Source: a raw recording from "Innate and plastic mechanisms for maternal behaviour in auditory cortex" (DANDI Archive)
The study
Virgin female mice can learn to retrieve isolated pups while co-housed with a mother and litter. The authors imaged calcium in auditory cortex neurons during pure tones, pup distress calls and calls morphed in tempo, to ask how much of the cortex's sensitivity to calls is innate and how experience and oxytocin shape it.

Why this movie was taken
It is one of many recordings across mice and sound sets, not chosen for what it shows. Mouse OXTHALO-17 (C57BL/6, halorhodopsin in oxytocin neurons) was imaged 24 h after her first pup retrieval. Earlier, during co-housing, slowed calls were played while her oxytocin neurons were inhibited. Here prototypical calls (those with the most common interval between syllables) were played; the sound times are not stored. It is in vivo two-photon imaging of synapsin-driven GCaMP6f in neurons, brighter as calcium rises with firing. There is one grey panel, with no motion or bleaching correction; scale not recorded. The clip is 59.14 s (232 frames, about 3.9 per second) from raw frames 435-668 of 1220, so it starts partway through the recording. A 3-frame running mean (0.8 s) and slight smoothing blur brief events; contrast is fixed (gamma 0.85).

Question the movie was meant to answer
Do any cells change brightness during the clip, which ones, when and for how long, and do they change together or separately?

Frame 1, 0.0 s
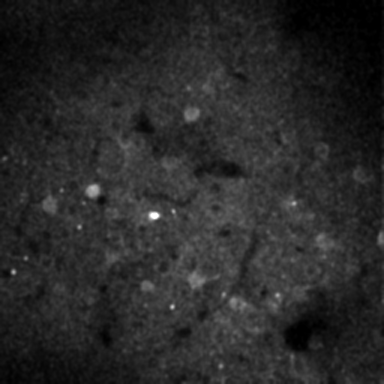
This is auditory cortex in a living mouse, where excitatory and inhibitory neurons lie in a felt of axons and dendrites, the neuropil, whose GCaMP6f probably gives the diffuse background glow. When a neuron fires, calcium enters through voltage-gated channels and GCaMP6f brightens within tenths of a second, then fades over roughly a second as calcium is cleared. In other work, sound drives sparse, unreliable responses in superficial cortex, so most neurons stay quiet on any trial. The experiment asks which neurons respond to pup calls at their usual tempo a day after this female's first retrieval, and whether oxytocin release during co-housing shaped that tuning.

At this moment only a few somata stand out from the neuropil. Faint rings, with dim nuclei, are healthy neurons with cytosolic sensor at low calcium. Several evenly filled, round cells may be firing, or may simply hold much sensor, including in the nucleus, as overexpressing cells do. One star-shaped soma sends out a process, probably a dendrite. The brightest compact spot is smaller than a soma and could be an active process, debris or autofluorescent lipofuscin. Dark gaps and channels are probably blood vessels, which exclude the sensor. One frame gives baseline brightness, not activity; only change over time will separate these.

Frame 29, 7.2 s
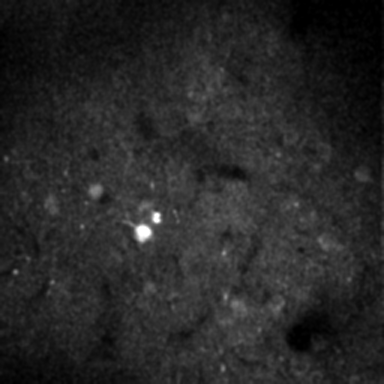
The cortex is probably shifting in depth under the microscope, as happens when an awake mouse moves, so different cells and processes pass through the imaged plane. The dark channels, probably vessels, blur at 3.6 s, sharpen by 4.9 s and change again by 7.2 s, while a round soma near one of them fades and thin processes appear elsewhere.

This complicates the most striking change: a soma with a fine process, probably a dendrite, is intensely bright at 7.2 s beside the compact spot, which has become two-lobed. A burst of firing could fill it with calcium, but a constantly bright cell entering the plane would look the same. If it vanishes when the vessels regain their earlier outline, motion is likelier.

The star-shaped soma is a better candidate for real calcium decline: it dims by 2.3 s and stays faint at 4.9 s, when its surroundings again resemble the start. A small spot nearby flares separately at 4.9 s, perhaps an active process.

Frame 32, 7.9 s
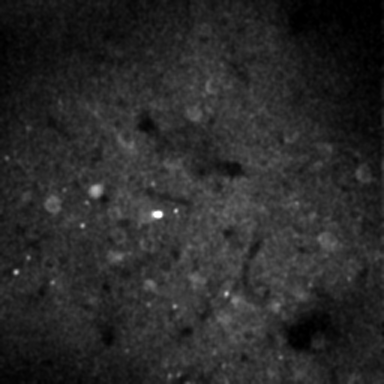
The tissue moves back through the focal plane, and this now best explains the intensely bright neuron. Its soma and fine process are still bright at 7.4 s but gone together by 7.7 s, faster than GCaMP6f usually fades after strong firing. The cell is at full brightness in just three successive frames, 6.9 to 7.4 s, which is what a single displaced scan leaves in a three-frame mean, so it was probably in the plane for only about a quarter of a second. In the same step, the probable vessels change outline, a thin dark channel, probably a capillary, emerges beside the compact spot, and faint ring-shaped somata come into focus, some near where the bright cell lay. That neuron probably sits just above or below this plane. It may be persistently bright from high calcium or heavy sensor expression, so its appearance cannot be counted as a call response.

The round soma beside a probable vessel brightens again as the plane returns, so its earlier fading was probably motion too. The compact spot stays bright while its two lobes merge into one, as expected of one stable structure recorded at slightly different places in the averaged scans. No neuron shows a clear calcium transient here.

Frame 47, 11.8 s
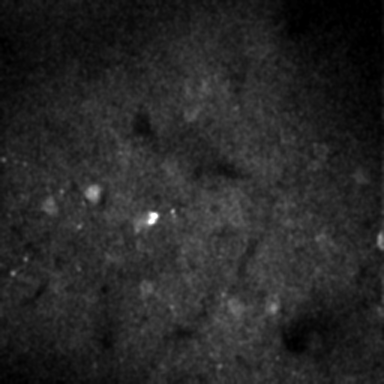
The cortex keeps shifting through the focal plane and no soma shows a convincing calcium transient, but one small process probably does. A spot beside a soma near the large dark region climbs from 9.2 s to a peak at 10.5 s and loses more than half of its signal by 11.3 s. The vessels and other cells are sharp and unchanged through that whole decline, and the spot was dim in an equally sharp field at 8.4 s. A local calcium rise in a dendrite or axon is therefore likelier than a change of depth, though the first part of the climb overlaps a movement.

That movement comes at 9.7 s, when the compact spot becomes two-lobed while the probable capillary beside it blurs; both largely recover at 10.5 s, then change again by 11.8 s, when several ring-shaped somata also fade. Such shared, reversible changes fit brain motion, perhaps from body movement, better than coordinated firing.

A faint glow beside the compact spot strengthens as its two lobes return, near the earlier bright neuron. This supports that cell lying just outside the plane.

The round soma beside a vessel stays bright throughout, suggesting heavy sensor or sustained calcium. The bright soma at the tissue margin appears as the field drifts sideways, so its appearance says nothing about firing.

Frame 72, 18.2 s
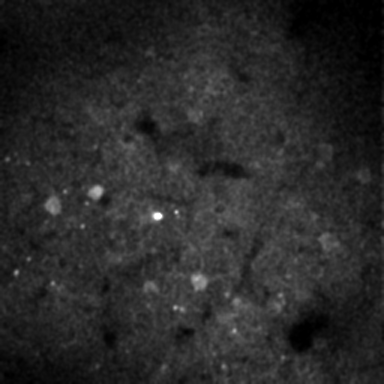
Two neurons probably fire close together near 18 s. The soma between the compact spot and the large dark region is barely visible at 16.1 s, faint at 17.2 s and clearly bright at 18.2 s, roughly three to four times its earlier signal, while the probable vessels keep nearly the same outline. The same cell had already risen more weakly at 13.1 s, in a sharp field, just before a movement hid it. The soma left of the vessel-side round cell rises first, from about 16.4 to 17.4 s, to about half as much again as its usual brightness.

That second rise is not explained by focus. Earlier in this interval the cell does dim and recover with vessel sharpness, but it now exceeds its level in any earlier sharp frame while the round cell beside it stays constant. Local depth remains a rival for both, because new small spots and thin processes appear at 18.2 s. A fade over the next second or two with the vessels steady would favour firing.

The intensely bright neuron beside the compact spot returns at 14.8 s as the vessels blur, and is gone by 16.1 s as they sharpen. It again fills only three frames, so it was probably in the plane for one scan, which strengthens the view that it is a persistently bright cell just outside the plane. The two firing candidates overlap in time, but no wider neuronal response is evident.

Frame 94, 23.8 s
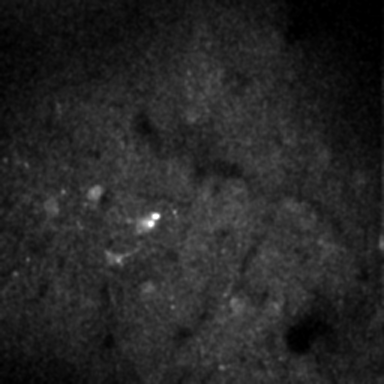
The neuron between the compact spot and the large dark region now strengthens its case for a real calcium transient. Its soma, clearly bright at 18.2 s, drops sharply by 19.2 s, then fades through 21.0 s and is nearly lost by 22.0 s, while the compact spot stays single and the probable capillary remains visible. This fast-then-slow decline fits calcium clearance after a brief burst. The soma left of the vessel-side round cell returns to its usual level over the same first second or two. The pair could have been active together, but a small depth shift could also have helped dim both; the round cell itself stays bright.

A different, star-shaped neuron below the compact spot probably fires next. It is a faint patch at 21.8 s, then its soma and a curved process, probably a dendrite, brighten between 23.0 and 23.6 s. The compact spot is still single then, the puncta beside it are unchanged and the vessels are sharp, so focus does not easily explain the rise. Only at 23.8 s does the tissue move, splitting the spot and blurring the vessels, with a glow beside it. The star-shaped cell stays bright through that step; its decay is the next test.

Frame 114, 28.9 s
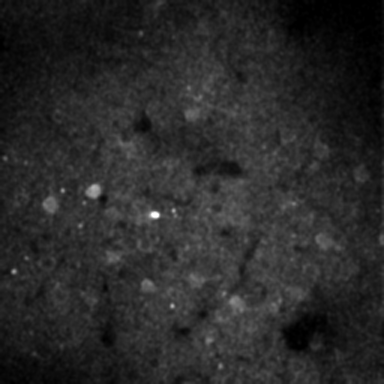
The star-shaped neuron probably fired and is now clearing its calcium. Its soma and process stay bright from 23.8 to 24.6 s even as the compact spot merges from two lobes to one and the vessels sharpen, so the brightness survives a change of depth. By 26.4 s, with the spot single and the capillary visible again, the soma is much fainter and its process nearly lost; it stays faint through 28.9 s. A fade over about two seconds fits GCaMP6f decay.

The soma left of the vessel-side round cell follows separately: dim at 27.1 s, it nearly doubles by 27.9-28.2 s and has lost most of that gain by 28.7 s, a brief transient like its rise near 17.5 s. The vessels are blurred at 28.2 s, so sharper focus does not easily explain the rise, and the round cell barely changes. It probably fired on its own, though a local depth shift remains possible. Without sound times, neither event can be tied to a call.

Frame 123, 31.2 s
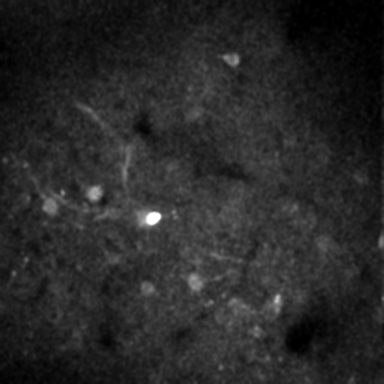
Several neurons and their processes probably take up calcium within about two seconds, before and during a movement of the tissue. Thin processes, probably dendrites, light up from 29.4 s: one runs to the soma left of the vessel-side round cell, one runs beside the upper vessel, and one lies near the long dark vessel. They brighten two- to threefold by 30.2 s while the vessels and round cell stay sharp and steady, so local calcium is likelier than a new depth, although thin processes are sensitive to small shifts.

Then, between 30.2 and 30.7 s, a tapered soma near the upper edge of the tissue goes from invisible to bright, and the soma between the compact spot and the large dark region, the cell that flared at 18.2 s, more than doubles. The small spot near the large dark region that flared at 10.5 s brightens with them. The round cell and other quiet somata do not change, which argues against a common focus effect. Near-joint firing is therefore plausible, and the coming decay will test it.

The probable vessels blur only from about 30.5 s onward, so movement overlaps the peak. The compact spot swells to about soma size with a glow beside it, perhaps because the intensely bright neuron lies closer to the plane, though saturation exaggerates its growth.

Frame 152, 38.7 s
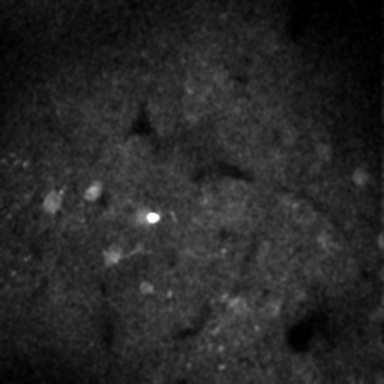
Calcium clears from the cells that lit up near 31 s, which supports firing rather than depth as the main cause. The tapered soma near the upper edge loses about half its signal by 32.5 s and most of the rest by 34.0 s. The cell between the compact spot and the large dark region fades gradually through 34.8 s and is lost at 37.4 s, and the long processes beside the upper vessel dim smoothly over the same two to three seconds, while the vessels regain and hold their outline. The compact spot does not shrink back fully and its glow persists, so either a slow depth shift remains or that structure holds raised calcium.

The star-shaped neuron, below the compact spot, probably fires again between 36.1 and 37.6 s. Its soma and several processes, probably dendrites, become bright at 37.4 s, although the compact spot, the two puncta beside it and the vessels look much as they did at 32.5 s, when the cell was barely visible. Returning to nearly the same plane favours a calcium rise over motion. It is dimmer at 38.7 s, as clearance would predict, but the puncta have merged into a streak, so depth may contribute.

The soma left of the vessel-side round cell begins to brighten by 38.7 s, separately from the star-shaped cell. The round cell dims at that moment, so sharper focus is an unlikely cause.

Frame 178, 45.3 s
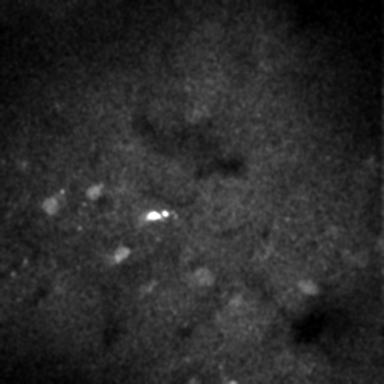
The soma left of the vessel-side round cell fires strongly, one of the clearest events so far. It steps up to about twice its usual brightness by 39.2 s, then climbs to about four times between 39.9 and 40.4 s, with fine processes lit on several sides. A second peak follows at 41.7 s, and the soma is still about twice its usual level at 44.3-45.1 s. Repeated bursts would hold its calcium up in this way. The field is steady for most of this and the round cell beside it does not change, so motion is a poor explanation.

Other elements act within the same two seconds. A spot on a thin process beyond the large dark vessel flares between 39.2 and 40.7 s, first with a length of the process, probably a dendrite. The cell between the compact spot and the large dark region appears with long processes at 41.0 s, peaks at 41.2 s and fades through 44.3 s. The compact spot swells from 40.4 to 41.0 s, so depth may expose some processes, but both somata outlast its return to a single spot by 42.0-43.0 s. Whether they share an input is unknown.

The star-shaped neuron holds level until 40.2 s and then drops just as the spot swells, so only part of its decline can be read as clearance; it stays faint once the plane returns.

At 45.3 s the spot splits and vessels blur, so the compact soma near the star-shaped cell's position, and another beside the large dark region, probably entered by motion.

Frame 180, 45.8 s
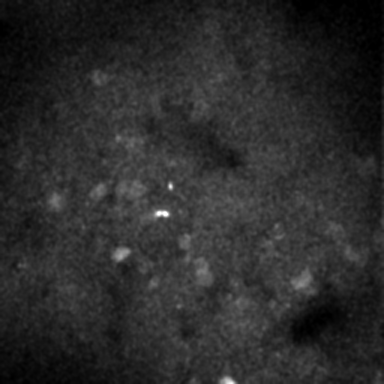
The cortex jolts under the microscope, mostly between 45.6 and 45.8 s, and no neuron shows a clear calcium transient. In that single step the probable vessels change outline, two faint somata appear beside the vessel-side round cell, a small bright punctum appears about two soma widths from the compact spot, and both the round cell and the soma to its left dim. Such mixed, simultaneous gains and losses fit motion better than coordinated firing. Because each frame averages three scans, one scan taken while the tissue lay elsewhere would add a weak second copy of every bright structure and dim the first. The punctum is therefore probably a displaced image of the compact spot itself.

The compact spot's row of lobes fits the same reading: they are probably its successive positions as the tissue slid sideways. Depth also changes, since some cells had no counterpart in the earlier field. The compact soma below the spot keeps its brightness but loses its tapered end, so it may be in the plane in only some of the averaged scans. The soma beside the large dark region changes shape, perhaps for the same reason.

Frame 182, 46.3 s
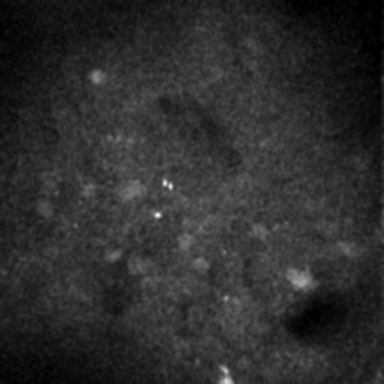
The cortex is still moving under the microscope, and this movement, rather than firing, best explains nearly all the changes. The compact spot loses its right lobe by 46.1 s and shrinks by 46.3 s, while the punctum two soma widths away becomes a pair. Each change fits one more displaced scan entering the three-frame mean and an older one leaving it, with a single structure imaged at up to three places. Excursions of about two soma widths within a quarter of a second, returning and repeating, suggest abrupt body movement.

The compact soma below the spot dims over the same half second. The vessel-side round cell and its left neighbour fade too, while the probable upper vessel takes on a longer, curved outline, so the plane's depth is probably changing as well.

The soma near the upper edge becomes rounder and brighter only in this last step. It could be firing, but the vessel change makes better focus likelier. The soma beside the large dark region stays bright, suggesting sustained calcium or abundant sensor.

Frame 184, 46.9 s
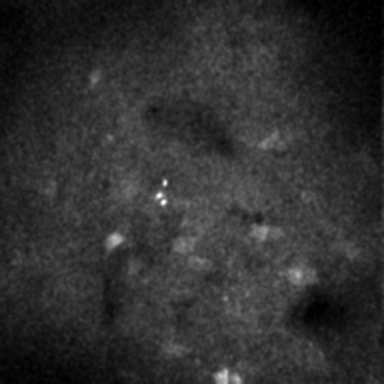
The cortex is probably jolting sideways between successive scans, as when a head-fixed mouse moves, and no neuron shows a convincing calcium transient. The compact spot gives the clearest evidence: three bright points are present at each time, and with each step one disappears, one appears and two stay in place. This is just what one jumping structure would leave in a three-frame mean.

Somata seem to be displaced the same way. The one below the spot, beside a dark channel, shows two lobes at 46.6 s and becomes a single, brighter body at 46.9 s, probably because two of its averaged images now nearly overlap. The upper-edge soma fades by 46.6 s, weakening the case that it had fired. An elongated soma near the upper vessel and a brighter pair nearer the large dark region appear as the vessels change outline, so motion, perhaps including depth, likely reveals them; firing there cannot be excluded.

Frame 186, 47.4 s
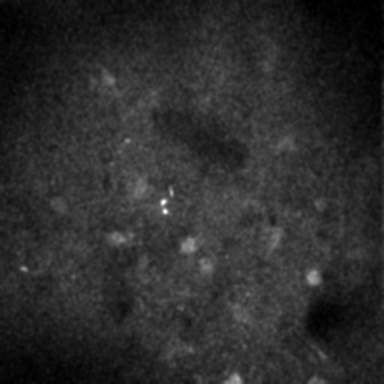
The cortex is probably still jolting sideways while it is scanned, and no neuron shows a convincing calcium transient. At each step the compact spot again loses one of its three images and gains one, which supports the last note's single jumping structure. The image added at 47.1 s is dim and stretched, so the tissue probably moved even as that structure was being scanned.

The brighter pair beside the large dark region is probably one neuron, not two: its left image weakens at 47.1 s as the right strengthens, leaving one round soma at 47.4 s. That soma holds sustained calcium or abundant sensor. The soma beside the dark channel does the reverse, spreading into two weaker images.

A soma between these brightens by 47.1 s and becomes compact as its fainter neighbour rounds up. Better overlap of averaged images explains both, though a small calcium rise in the brighter cell cannot be excluded. The probable upper vessel and the dark region shift the same way, so the whole tissue moved.

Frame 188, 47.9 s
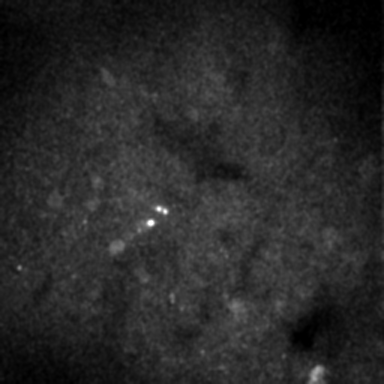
The cortex is probably still jolting, now with a change in depth, and no neuron shows a convincing calcium transient. The compact spot keeps its pattern of losing one of three images and gaining one at each step. The vessel outlines and the large dark region shift in broadly the same direction.

The image added at 47.6 s is large and trails a faint, beaded streak, perhaps a dendrite or axon brought into view. A round soma appears at the streak's far end only at 47.9 s. The two may come from different scans, so their apparent connection is unproven; the soma could be the one beside the dark channel returning.

The round soma beside the large dark region and the pair below the compact spot dim together at 47.6 s and are lost by 47.9 s. Leaving the plane explains this better than shared calcium clearance, and weakens the earlier hint of a calcium rise in the brighter cell of that pair.

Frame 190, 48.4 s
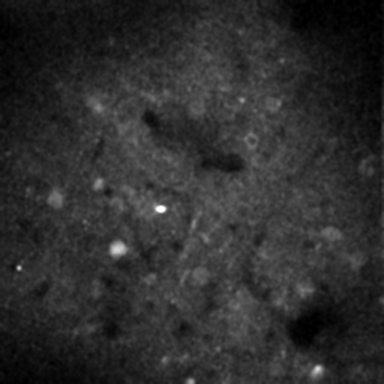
The cortex is probably settling after its jolts, so successive scans overlap and dimly averaged neurons return; no calcium transient is certain. The compact spot's upper two images merge by 48.1 s, and its lower image drops out by 48.4 s, leaving one elongated body. The probable upper vessel sharpens, and a ring-shaped soma, its nucleus free of sensor, emerges beside it at 48.1 s and persists.

The round soma at the end of the former streak brightens at each step and is strongest at 48.4 s. A constantly bright cell would do this as it filled one, two, then three of the averaged scans, though a calcium rise could add to it. The streak vanishes with the lower spot while this soma stays, so their apparent connection was probably two different scans combined.

The probable vessel-side round cell and its left neighbour recover together, and thin processes, probably dendrites, appear beside the spot, all better explained by returning focus than by shared firing.

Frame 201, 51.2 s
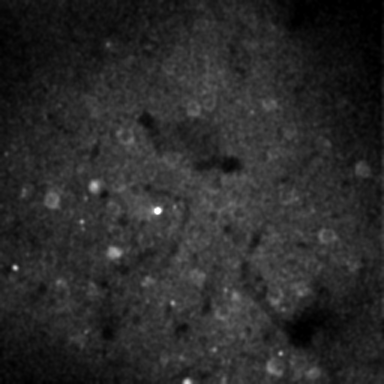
A neuron near the tissue margin, just beyond the large dark region, very probably fires. This is the clip's strongest case for a calcium transient. Its soma is faint at 48.9 s, intensely bright at 49.4-49.7 s with a thin process, probably a dendrite, and clearly dimmer by 50.2 s. At 51.2 s it remains as a dim ring around its nucleus, so it faded without leaving the plane. The vessels and compact spot stay steady throughout, and the rapid rise with slower decay fits a burst of firing followed by calcium clearance.

Its right-hand neighbour declines gradually from 48.4 s without a matching rise, so the two do not clearly fire together.

The cortex has largely settled. The compact spot rounds into one, supporting the single-structure reading, and several quiet somata resolve into rings. A slow depth drift probably continues: upper puncta fade, and the soma below the spot dims and flattens. The soma near the upper edge peaks at 48.9 s and fades with those puncta, so its firing is uncertain.

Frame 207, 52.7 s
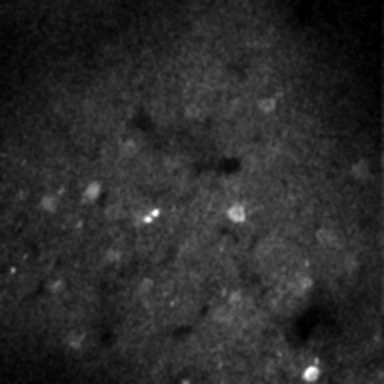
Two neurons probably fire within about half a second, although the cortex moves in depth at the same time. A soma between the compact spot and the nearest dark vessel is a faint ring at 52.0 s, clear at 52.2 s and brightest by 52.5 s. Its nucleus stays dim, so heavy sensor filling the whole cell is unlikely, and its cytosol far outshines the other rings, which suggests raised calcium. At the tissue margin, the right-hand neighbour of the cell that fired at 49.4 s brightens from 52.2 s to an intense peak at 52.5 s, near where it lay dimly at 51.2 s. Its left neighbour fades away, so the two again do not brighten together.

Depth remains a rival: from 51.7 s the vessels blur, quiet rings disappear and the vessel-side soma changes shape. The soma below the spot brightens at 52.0 s and is faint by 52.7 s, probably through motion. Both candidates are still bright, so their decay is the next test. Whether they share an input is unknown.

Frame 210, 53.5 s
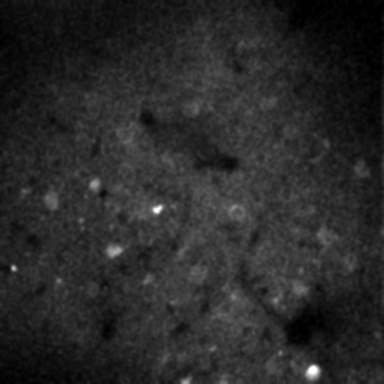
The ring-shaped neuron between the compact spot and the nearest dark vessel passes its decay test, so it probably did fire. Its cytosol dims at each step from 52.7 s, fastest at first, yet a faint ring around the dark nucleus remains at 53.5 s beside a little-changed vessel end. The cell therefore faded without leaving the plane, at a speed that fits calcium clearance after a brief burst. Another ring beyond that vessel also fades, so a depth shift may contribute.

The right-hand neuron at the tissue margin stays intensely bright. Repeated firing could hold its calcium up, but a persistently bright cell moving into the plane would look similar, so this pair probably do not share one simple transient.

The soma below the compact spot returns in steps as the spot resolves from separate images into one body and a probable capillary sharpens near the large dark region. Settling tissue explains that return better than firing, and also the vessel-side cell's change from elongated to compact.

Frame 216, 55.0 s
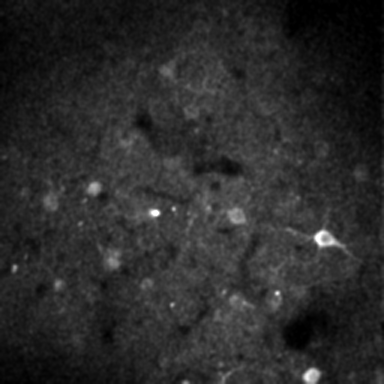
A neuron beyond the dark vessel near the ring-shaped cell very probably fires, making this one of the clip's strongest calcium rises. Its soma is already a dim ring from 53.5 to 54.5 s, then brightens steeply by 54.8 s and further by 55.0 s, to more than four times its usual signal, so the cell did not simply enter the plane. Its nucleus stays darker than the cytosol, and processes light up on both sides; they are probably dendrites, where back-propagating spikes could open calcium channels. Its decay is the next test.

The cortex also shifts in depth: quiet rings sharpen by 54.0 s and fade by 54.3 s, then new puncta and an upper soma appear. The ring-shaped cell that fired at 52.5 s becomes more evenly filled and brighter from 54.5 s. A cut nearer its edge, missing the nucleus, explains that as well as renewed firing, so joint activity is unproven.

The right-hand margin neuron holds its brightness until 54.0 s and then loses about a third of it by 54.8-55.0 s. That fits calcium clearing after sustained firing better than abundant sensor, though the depth shift may contribute.

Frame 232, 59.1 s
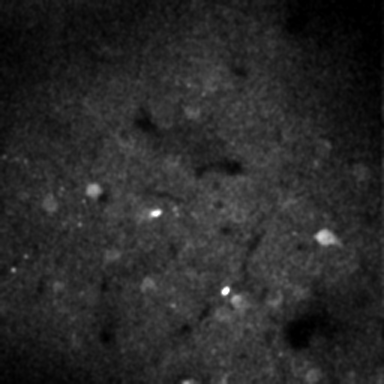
The neuron beyond the dark vessel probably fires again before its calcium clears. After 55.0 s its processes are mostly lost and its soma dims by 55.8 s, then the soma brightens to a second peak at about 57.0 s and declines slowly through 59.1 s. Thin dendrites hold little calcium per unit of membrane, so faster clearance there is plausible. However, the dark nucleus disappears too, which suggests a different depth of the cell is now in focus.

The ring-shaped cell also dims at 55.8 s, partly returns by 57.1 s and is lost by 59.1 s. This parallel favours some shared motion, so joint firing is unproven.

The right-hand margin neuron fades steadily to a dim soma, halving about every two seconds. Slow calcium clearance after sustained firing explains this well, though drift could add to it.

A punctum at the lower end of the long dark vessel rises about fivefold between 56.1 and 57.1 s and stays intense. The vessels hardly change during the rise, and the same punctum flared for over a second at 4.9 s, so it is probably a dendrite or axon with raised calcium rather than a persistently bright structure brought in by drift. The spot near the large dark region that flared at 10.5 and 31 s had peaked again at 55.3 s and fades as this one rises, so the two act separately.

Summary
Auditory cortex neurons fire sparsely. Each burst admits calcium and brightens GCaMP6f, which then fades over about a second or more. Here, brain motion repeatedly changed which cells lay in the imaged plane, most violently from 45.3 to 48.4 s, when the tissue jumped about two soma widths between scans. The intensely bright neuron beside the compact spot, seen near 7 and 14.8 s, filled just three frames each time, as a single displaced scan would, and is best explained by motion.

Individual neurons very probably fired around that motion, some repeatedly. The soma left of the vessel-side round cell rose near 17.5 and 28 s, then fired most strongly from 39 to 45 s. The cell between the compact spot and the large dark region rose at 13.1, 18.2, 31 and 41.2 s, and was also bright at the start. A star-shaped cell below the spot rose at 23.6 and 37.5 s; it is a different cell from the opening star-shaped soma. A soma near the upper edge rose at 30.7 s and decayed by about 34 s.

Later came two margin neurons, at 49.4 and 52.5 s, a ring-shaped cell at 52.5 s, and a neuron beyond the dark vessel from 54.8 s, still bright at 59.1 s. Most other cells showed no change, but few-spike events are often missed in population imaging (PMC8060029), so they need not have been silent.

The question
The movie largely answers it: some cells change brightness, both before and after the jolts. The best supported are the left soma, about four times its usual brightness at 40.4 and 41.7 s and still raised at 45 s; the first margin neuron, bright by 49.4 s and dimming for about two seconds; and the neuron beyond the vessel, flat for the first 45 s, rising after 54.5 s, peaking again near 57.0 s and outlasting the clip. The right-hand margin neuron jumped at 52.5 s and faded over about six seconds. The ring-shaped cell peaked at 52.5-52.7 s and faded for about a second, but depth also changed then.

Firing is partly separate and partly close in time. The star-shaped cell and the first margin neuron act alone. The left soma and the central cell rise within about a second of each other near 18 and 41 s, and the central cell and the upper soma rise together at 30.7 s. In a tone recording of the same field, the left soma, central, upper and star-shaped cells also rise and decay, while the ring-shaped, margin and beyond-vessel cells stay flat. The recurring cells are therefore not shown to prefer calls. Without sound times, no event can be tied to pup calls.

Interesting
1. The margin, ring-shaped and beyond-vessel rises follow within about seven seconds of the strongest jolts, and these cells were flat for the 45 s before. Movement or arousal might raise firing: in other work about 6% of auditory cortex neurons were modulated by brief spontaneous whisking (PMC13326863). A sound could equally have caused both. Confidence is low, because other cells fired strongly without such jolts and two of these cells lie at the margin of the tissue. Motion-corrected recordings with body and face video and sound times would test this.

2. A punctum at the lower end of the dark vessel flares at 4.9 s and again from 56 s, both times in a nearly steady field, and it also rises and falls in the tone recording. It is probably a dendrite or axon with its own calcium events. Confidence is moderate. Fast volumetric imaging with a calcium-insensitive red label would separate calcium from depth.

3. The round vessel-side soma is evenly filled and varies little whenever the field is sharp, in this clip and in the tone recording. Abundant sensor reaching its nucleus is likely; in other work nucleus-filled GCaMP6 neurons respond less (PMC9699699). Confidence is moderate. Cell-attached recording or later staining for sensor level would help.

